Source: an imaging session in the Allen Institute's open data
# A motor cortex neuron that earns the water and then keeps firing

For nineteen minutes, a single neuron in a mouse's motor cortex controlled a water spout. When the cell fired, the spout came closer. It brought the spout all the way in on 91 of 98 trials, which looks like mastery.

Yet the neuron fired in long bouts, and about three quarters of its activity fell after the water had been delivered. The next trial could not start until the cell fell quiet, so this firing had a price: it held up the task for as long as 28 seconds at a stretch, and the delays used up a third of the session. Meanwhile most of the cell's neighbours did the opposite. They were active while the mouse waited for the spout and subsided once it had drunk.

In this session, a cortical neuron satisfied a reward rule by becoming more active in general, with little sign of learning when to start or stop.

## The circuit and the experiment

The upper layers of motor cortex, layers 2 and 3, combine input from sensory cortex, other frontal areas and the thalamus. Their excitatory cells contact one another, recruit local inhibition, and drive the deeper cells that send commands to the brainstem and spinal cord. It is usually hard to say what one such neuron contributes to an action. A brain–computer interface removes that uncertainty, because the experimenter decides which cell matters.

In the published version of this task, the chosen or "conditioned" neuron raises its activity over tens of trials, and more than most cells around it (Daie and colleagues, 2026, bioRxiv preprint). That study supplies the expectation against which this one mouse can be read.

The mouse was a seven-month-old female with her head held under a two-photon microscope. A transgene targeted a calcium indicator and the light-gated channel ChRmine to glutamate-releasing neurons of the VGLUT2 lineage. She had also received a virus carrying a second indicator that is not restricted to that class. The recorded cells are therefore probably, but not certainly, excitatory. They lay in primary motor cortex at a nominal depth of 100 micrometres, about the top of layer 2.

Twenty-two hand-picked cells were followed through four minutes of rest and then the task. Activity is given as ΔF/F, the rise in fluorescence relative to baseline, so 1.0 means a doubling. It reflects bursts of spikes, blurred over about a second.

Each trial began with the spout pulling away from the mouth and a sound. The conditioned neuron then had ten seconds to move the spout six millimetres, at a speed that grew with its fluorescence. The spout followed the cell with a delay of about a tenth of a second. After a reward, the apparatus waited for the cell to return to baseline and sounded the next cue two seconds later. The experimenter made the rule harder four times, ending with roughly a seventh of the starting sensitivity.

The mouse's earlier training is not documented. Licks registered only when the tongue touched the spout, which it could do over the last millimetre or so of travel. She met the spout before it had fully arrived on 67 of the 91 rewarded trials, typically by 0.2 seconds, which suggests that she knew the routine.

## The neuron is most active when activity no longer pays

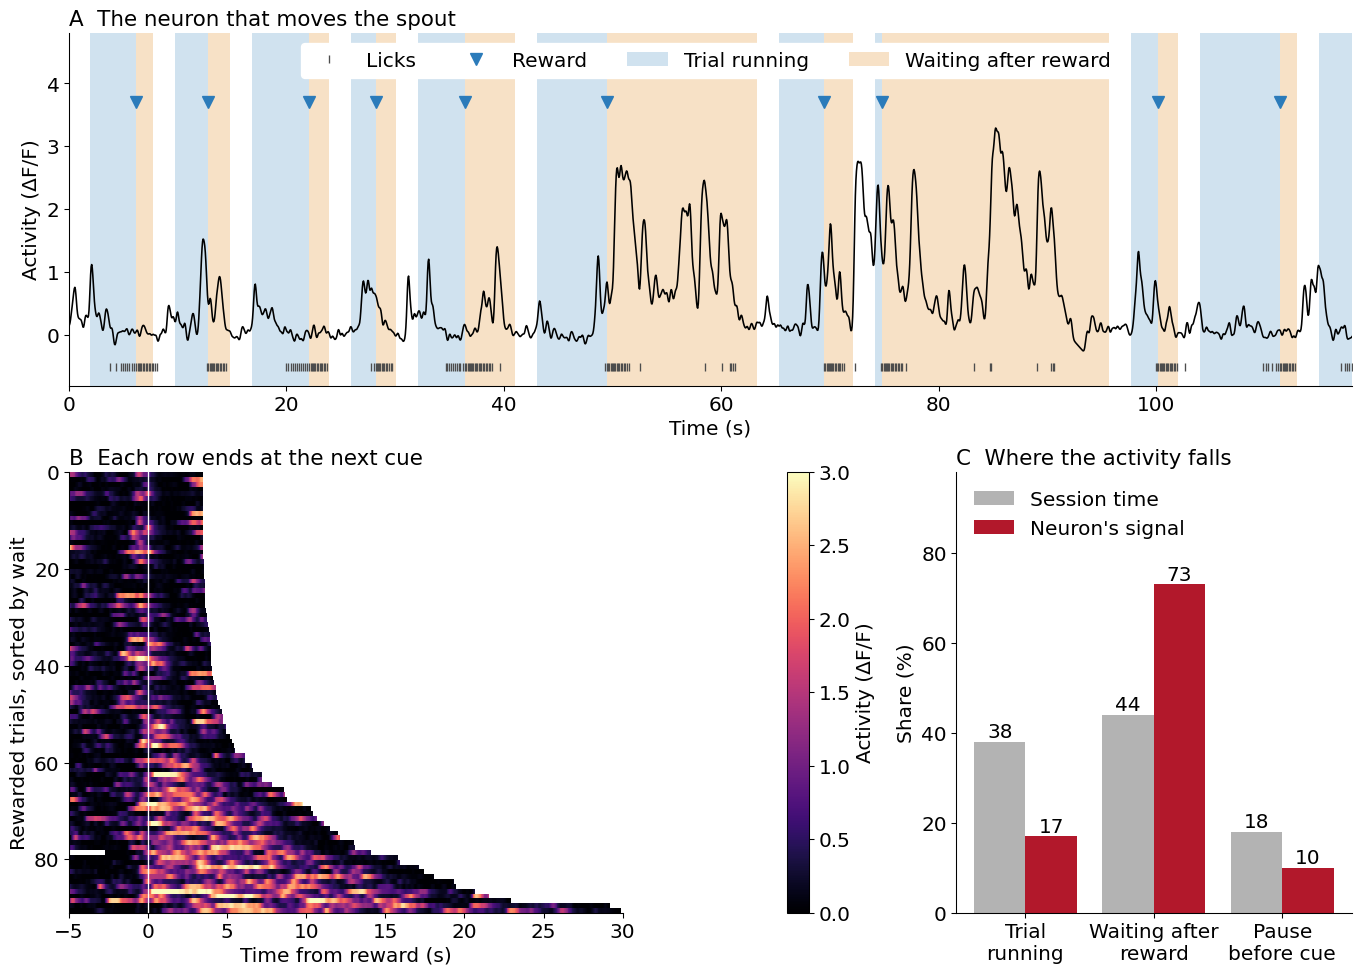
The conditioned neuron fired in bouts, clusters of calcium peaks separated by quiet spells. Half of its 105 bouts lasted about two seconds or less, but 36 ran beyond five seconds and the longest lasted 26. The spout needed only the beginning of a strong bout to complete its journey. The rest spilled into the wait after reward.

Those waits occupied 44% of the session and contained 73% of the neuron's summed signal. The trials themselves occupied 38% of the time and contained 17%. The median wait was only 2.3 seconds, but 29 of the 91 exceeded five seconds and 16 exceeded ten. Together they added 365 seconds beyond the minimum that the apparatus required, and the cell was above 0.5 ΔF/F for two thirds of that time. The main bout of drinking was typically over in 1.6 seconds, so the long episodes far outlasted it.

It is tempting to call this a reward response, but the rule itself creates much of the pattern. A trial ends when the cell becomes active and a wait ends when it becomes quiet, so any cell that fires in long bouts will do much of its firing in the waits. The neuron's own resting activity, matched to its slightly brighter task baseline and played through a simulation of the same rules, put 43–82% of its signal after the imaginary rewards, depending on the difficulty. No water was involved.

The finding is thus that the neuron kept a slow, bout-like way of firing even though it was costly. Daie and colleagues also saw activity after reward delay the next trial, by about a second more as mice learned. Here the delay was one of the main limits on how fast the mouse could earn water. Bouts lasting tens of seconds far exceed the decay of the indicator, and probably reflect sustained input linked to a posture or behavioural state.

## Activity stepped up at the start and then stayed level

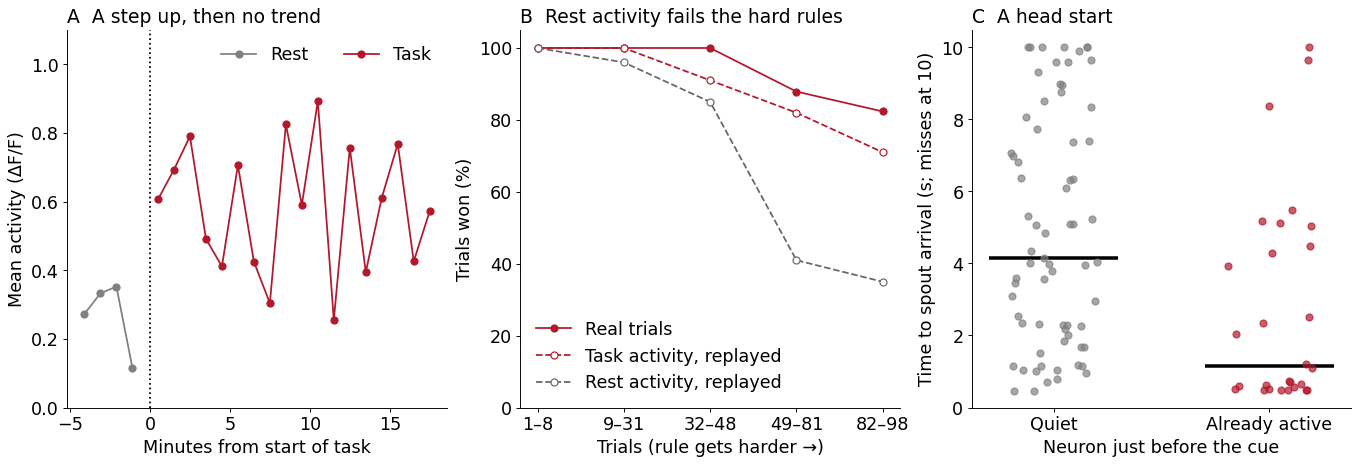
The neuron was twice as active in the task as at rest, averaging 0.58 against 0.28 ΔF/F. The change lay mainly in how often it fired. Calcium peaks rose from 6.7 to 16 per minute, while their median size moved only from 1.5 to 1.7.

The whole increase was present in the first minute. Across successive thirds of the session the neuron averaged 0.60, 0.58 and 0.57. Its gain of 0.30 was the largest among the 22 cells; the next was 0.21, and the median neighbour gained only 12%. It was not alone, however: three neighbours also roughly doubled their activity, from lower starting levels.

The extra activity mattered once the rule became hard. At first the threshold for moving the spout sat at the cell's baseline, so even small fluctuations counted. Baseline-matched resting activity would have won nearly every trial under the two easiest settings, and early success says little about control. Under the two hardest settings, resting activity won only 35–41% of simulated trials, whereas task activity won 71–82%. The mouse actually won 43 of those 50 trials. As the rule tightened, the median time to bring in the spout lengthened from 1.4 to 5.1 seconds.

One measure does look like learning. Activity in the last second before reward grew from 0.60 in the first 31 trials to 1.09 in the last 17. But a harder rule demands a larger burst before it pays. Simulated trials drawn from random moments of the session, with no learning possible, gave much the same growth, from 0.48 to 1.08. When all real trials were scored under one fixed hard rule, success rose from 76% in the first third to 88% in the last, but the trend in speed was not reliable (p = 0.15). A small improvement remains possible.

The simplest explanation is that entering the task changed the input to this cell, through arousal, movement or a habit carried over from earlier days. That change was enough to keep the water coming, which may have left little pressure to learn more.

## Fast trials often began before the cue

In the two-second pause before a trial, firing neither moved the spout nor postponed the cue. On 28 trials the neuron had already become active again in that pause. The spout then arrived in a median of 1.2 seconds, against 4.1 seconds on the 69 trials when the cell was quiet (p = 0.001). Such head starts accounted for 15 of the 27 trials completed in under a second and a half.

The cue may have added a push. From a quiet state, the neuron began bouts at a rate of 20 per minute just before the cue, 32 per minute in the 0.6 seconds after it, and 12 per minute later in the trial. The rise at the cue rests on only 14 bouts and could be chance (p = 0.2). The later rate comes only from trials that the cell had not already won, yet it was still more than twice the resting rate of about five per minute.

The previous trial left no detectable mark on performance. Neither its duration nor the length of the wait after it predicted the speed of the next trial, and one long wait did not predict another (all correlations within 0.08 of zero). Even a long episode of firing did not seem to tire the cell or prime it. Each trial appears to have sampled afresh from an ongoing fluctuation.

## The neighbours subside in the long waits and restart with the next trial

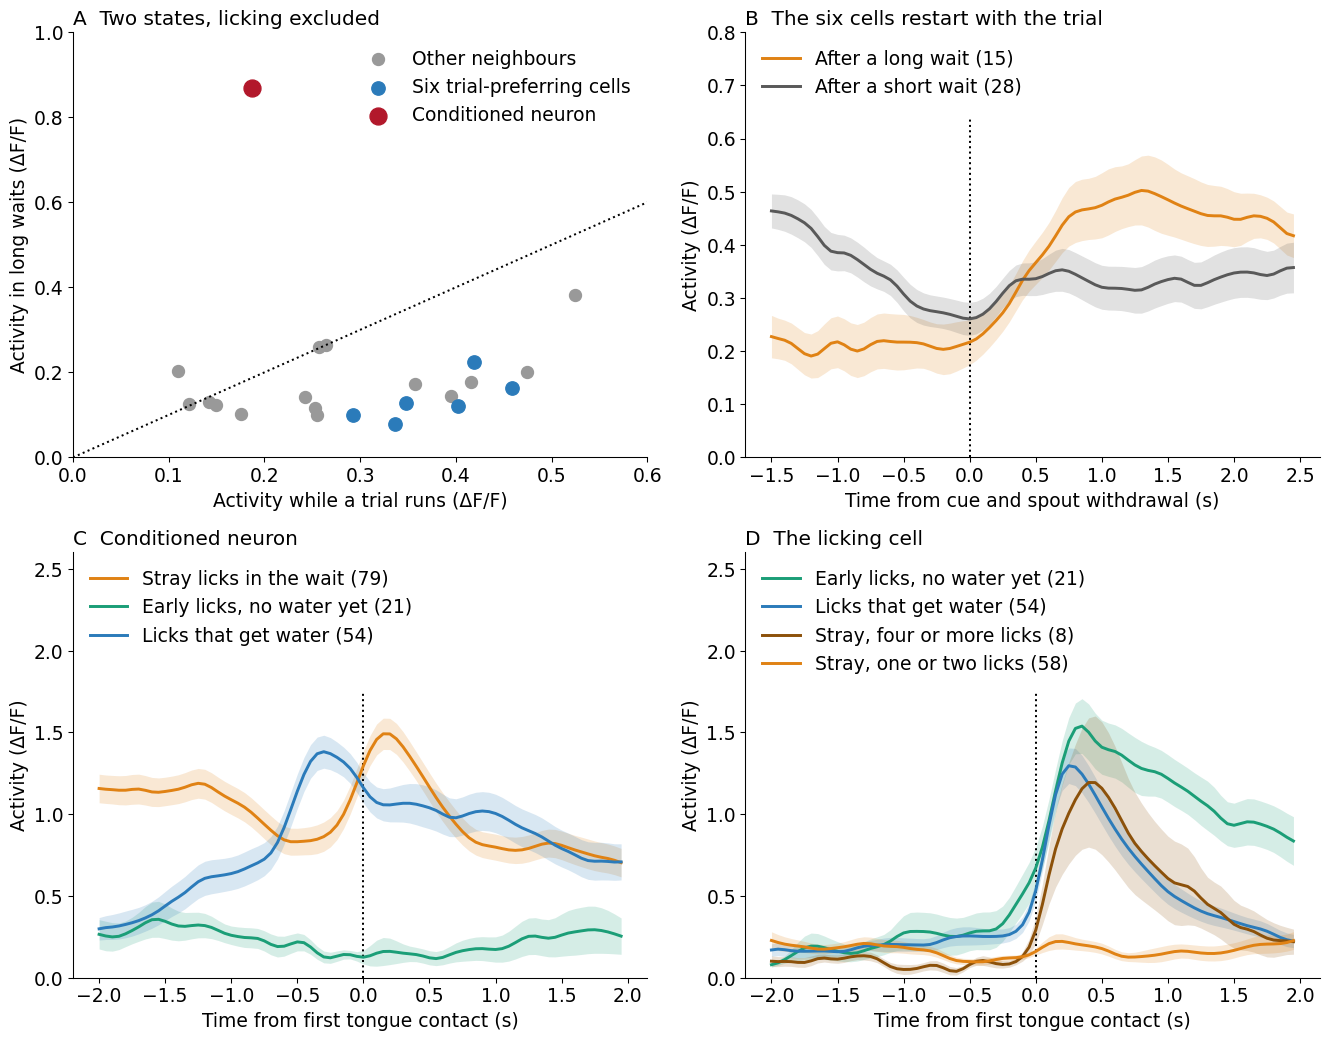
The surrounding cells were active intermittently. The median cell spent 16% of the task above 0.5 ΔF/F, and typically four of the 22 were above that level at once. Hand-picked cells probably overstate how active the layer is as a whole.

Most neighbours preferred the part of the task in which the conditioned neuron was quiet. With periods of licking set aside, 17 of 21 were less active in long waits than while a trial was running. The six clearest (each p < 0.01) fell on average from 0.37 to 0.15 ΔF/F, and only one cell reliably showed the reverse. Without the conditioned neuron, the population ranked a held-out wait against a held-out stretch of trial correctly 82% of the time; shuffled labels never exceeded 68%. The long waits therefore seem to have been a state of the local network as well as of one cell.

That state shaped the response to the next trial. After waits longer than five seconds, the six trial-preferring cells rose from 0.20 to 0.50 within about a second of the cue. After waits under 2.5 seconds they hardly changed, going from 0.31 to 0.33. This comparison rests on 15 and 28 trials slow enough to keep the reward out of the picture. The difference also held for all 21 neighbours pooled (p = 0.01). The start of a trial, whether through the sound or the withdrawal of the spout, seems to rouse a network that has settled, and to do little to one that is still engaged.

The conditioned neuron and the six cells were not fixed rivals. Their correlation was −0.26 over the task, but only −0.10 within trials and slightly positive at rest. Something outside the circuit may set both, because the brain sat in a slightly different position in the two states. After allowing for that displacement, only one of the six still differed individually, although the population still separated the states 78% of the time. Shifts of focus could contribute to the signals, or body movement could drive both the cells and the displacement.

A plausible guess is that the mouse fidgets, strains or licks the air while the spout is away and settles after drinking, and that different cells follow each condition. There is a precedent in whisker motor cortex, where about half of layer 2/3 cells reduce their firing when whisking begins (Sreenivasan and colleagues, 2016, Neuron).

## The conditioned neuron bursts with stray licks

The mouse was not entirely still in the waits, when the spout stayed at her mouth. She touched it on 79 separate occasions at least two seconds after a reward, usually with just one or two licks. The conditioned neuron dipped and then burst around these stray licks. From an already raised level of about 1.15 ΔF/F, it fell to 0.85 half a second before contact and peaked at 1.5 just after. The rise from the dip averaged 0.56. Random moments in the same waits gave −0.06, and none of 1,000 such comparisons came close. Licks account for only part of its firing, though: about half of its peaks late in the waits fell within 0.6 seconds of a lick, where chance would put 40%.

The rise began roughly 0.15 seconds before the tongue made contact, so touch on the tongue is unlikely to have started it. Many neighbours also rose at these moments, but their median change was only 0.11. A nearly silent cell did not change at all, which argues against a simple brightening of the whole image.

The neuron was not a general licking cell. Its correlation with lick rate was just 0.14, and it showed no rise when the mouse licked early at a spout that had not yet arrived. That last contrast is partly built in, since a burst would have ended the trial. A reasonable guess is that the cell takes part in some small act after drinking, such as mouthing or grooming, which sometimes brings the tongue to the spout. This would explain why its bouts continue when they have stopped being useful.

## Cells that seem to signal reward follow the licking

Nine of the 21 neighbours increased their activity in the second after reward and two decreased it. The cue, by comparison, reliably moved no more than four on slow trials. But the nine mostly followed the licking rather than the water. Six of them also rose when the mouse licked early and got nothing yet, and as a group they did not rise further when water arrived during licking that was already under way.

The clearest of the nine was almost silent at rest, with four large events in four minutes. In the task it produced about seven per minute and exceeded 1.0 ΔF/F around 70 of the 91 rewards. It would pass for a reward cell, but it did not need the water. It rose by 0.86 when a lick bout brought water at once, and by 1.13 when the mouse began licking too early.

At stray licks it rose by only 0.27, largely because most were so brief. One or two stray licks raised it by about 0.1, and three by 0.6. The eight stray bouts with four or more licks in the first half second raised it by 1.0, as much as drinking did. Its correlation with lick rate, 0.55, was the highest of any cell.

Two cells in the same patch of cortex thus accompanied tongue contact in different ways. This one grew with runs of licks, whether or not water was due, and probably receives a motor or sensory signal of rhythmic licking. The conditioned neuron burst just as strongly with one or two stray licks as with more.

The licking cell's correlation with another cell active around reward rose from 0.01 at rest, when both were nearly silent, to 0.51 in the task. It was still 0.40 away from recorded licks. Shared input, perhaps tied to mouth movements that miss the spout, could produce this without any change in the synapses between them.

## Driving a few cells barely moves the others

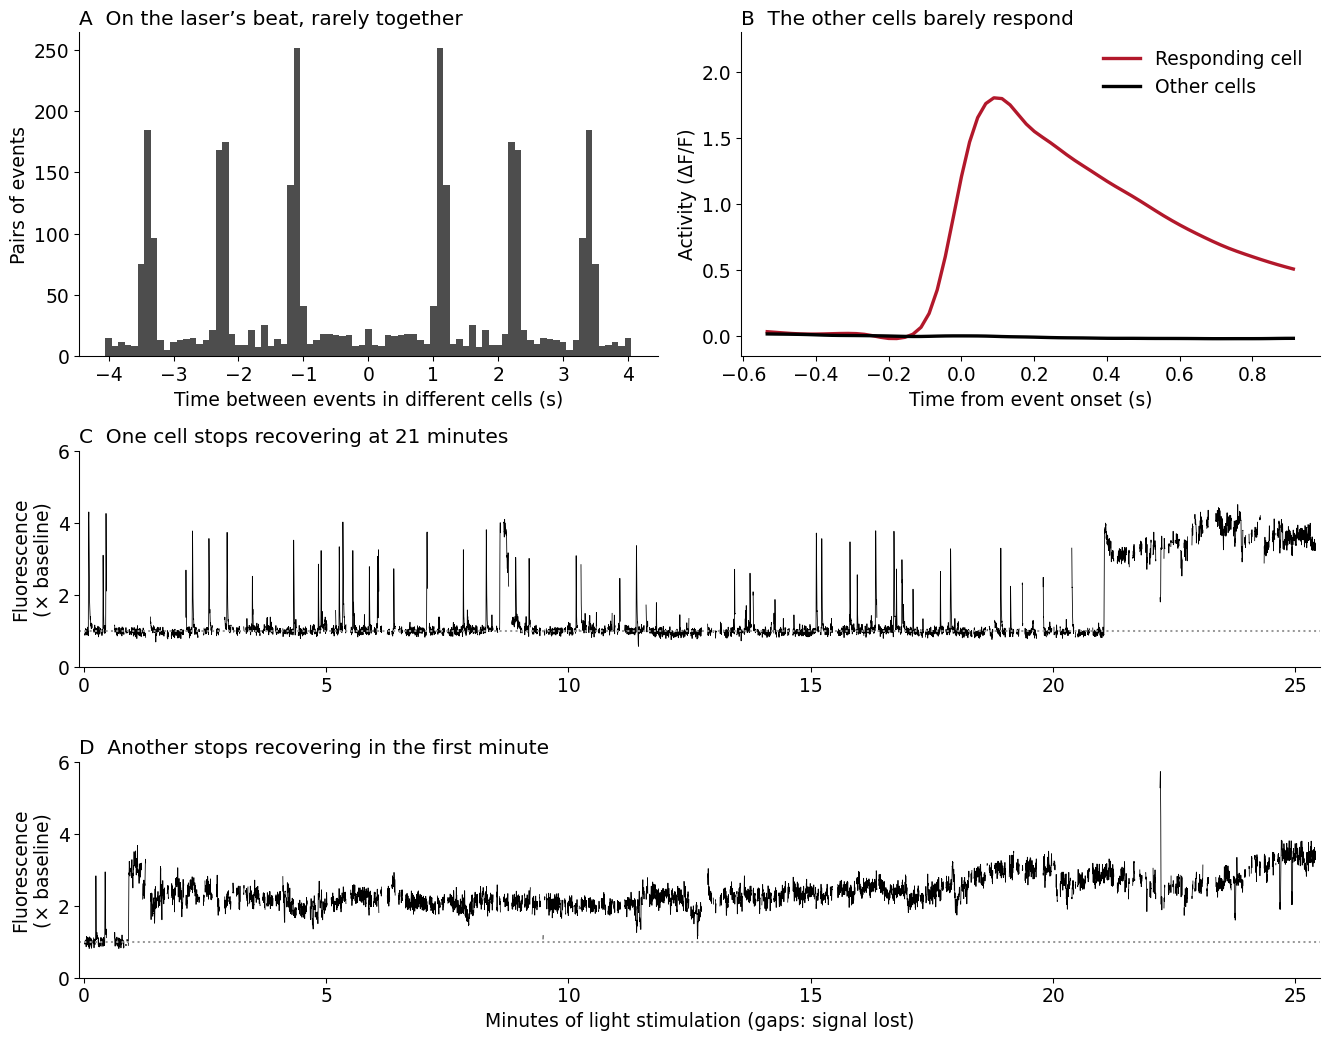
After the task, a second laser stimulated one of 80 groups of four targets about once every 1.13 seconds for 25 minutes. A separate list of 20 cells was monitored, with about a quarter of the time lost to signal dropouts. The exact times and targets of the pulses are not available, but the cells reveal the rhythm. Among 632 abrupt calcium events in the first 21 minutes, 90% of the short intervals between successive events fell on multiples of that beat, against 27% expected by chance.

Sixteen cells responded at least 15 times each. The median event reached 1.7 ΔF/F, comparable to the conditioned neuron's natural peaks. Yet only 6% of events coincided with an event in another monitored cell, so each pulse seems to have hit at most one of them and spread no further. The other cells changed on average by less than 0.01 ΔF/F. Of 304 directed pairs, one showed a clear effect, a rise of about 0.15. Stray light could explain that as well as a synapse could.

This fits recordings from layer 2/3 of sensory cortex, where a single excitatory input has little effect on the firing of other excitatory cells but can recruit fast inhibitory ones (Jouhanneau and colleagues, 2018, Nature Communications). Weak connections would be invisible here, and the cells may have been far apart. Still, the result makes it less likely that a brief burst in one neuron could itself switch the surrounding network between states.

Two cells showed the limits of such stimulation. One recovered from dozens of events, then at 21 minutes jumped to about 3.7 times its baseline fluorescence and stayed there for the remaining four minutes. The other gave two normal responses, jumped within the first minute, and remained at two to three times its baseline for the next 24. Most other cells kept their baselines. Sustained depolarisation or injury with calcium overload is the likely cause.

## What the session suggests

In this one mouse, the conditioned neuron became more active as soon as the task began, stayed at that level, and kept firing long after each strong bout had done its job. Its neighbours divided the same minutes into waiting for the spout, licking and settling afterwards. The interface seems to have tapped a cell that already had a role in the animal's behaviour around drinking. On that reading, which remains a hypothesis without measurements of the face and limbs, the neuron's existing inputs supplied both the high success rate and the long delays.

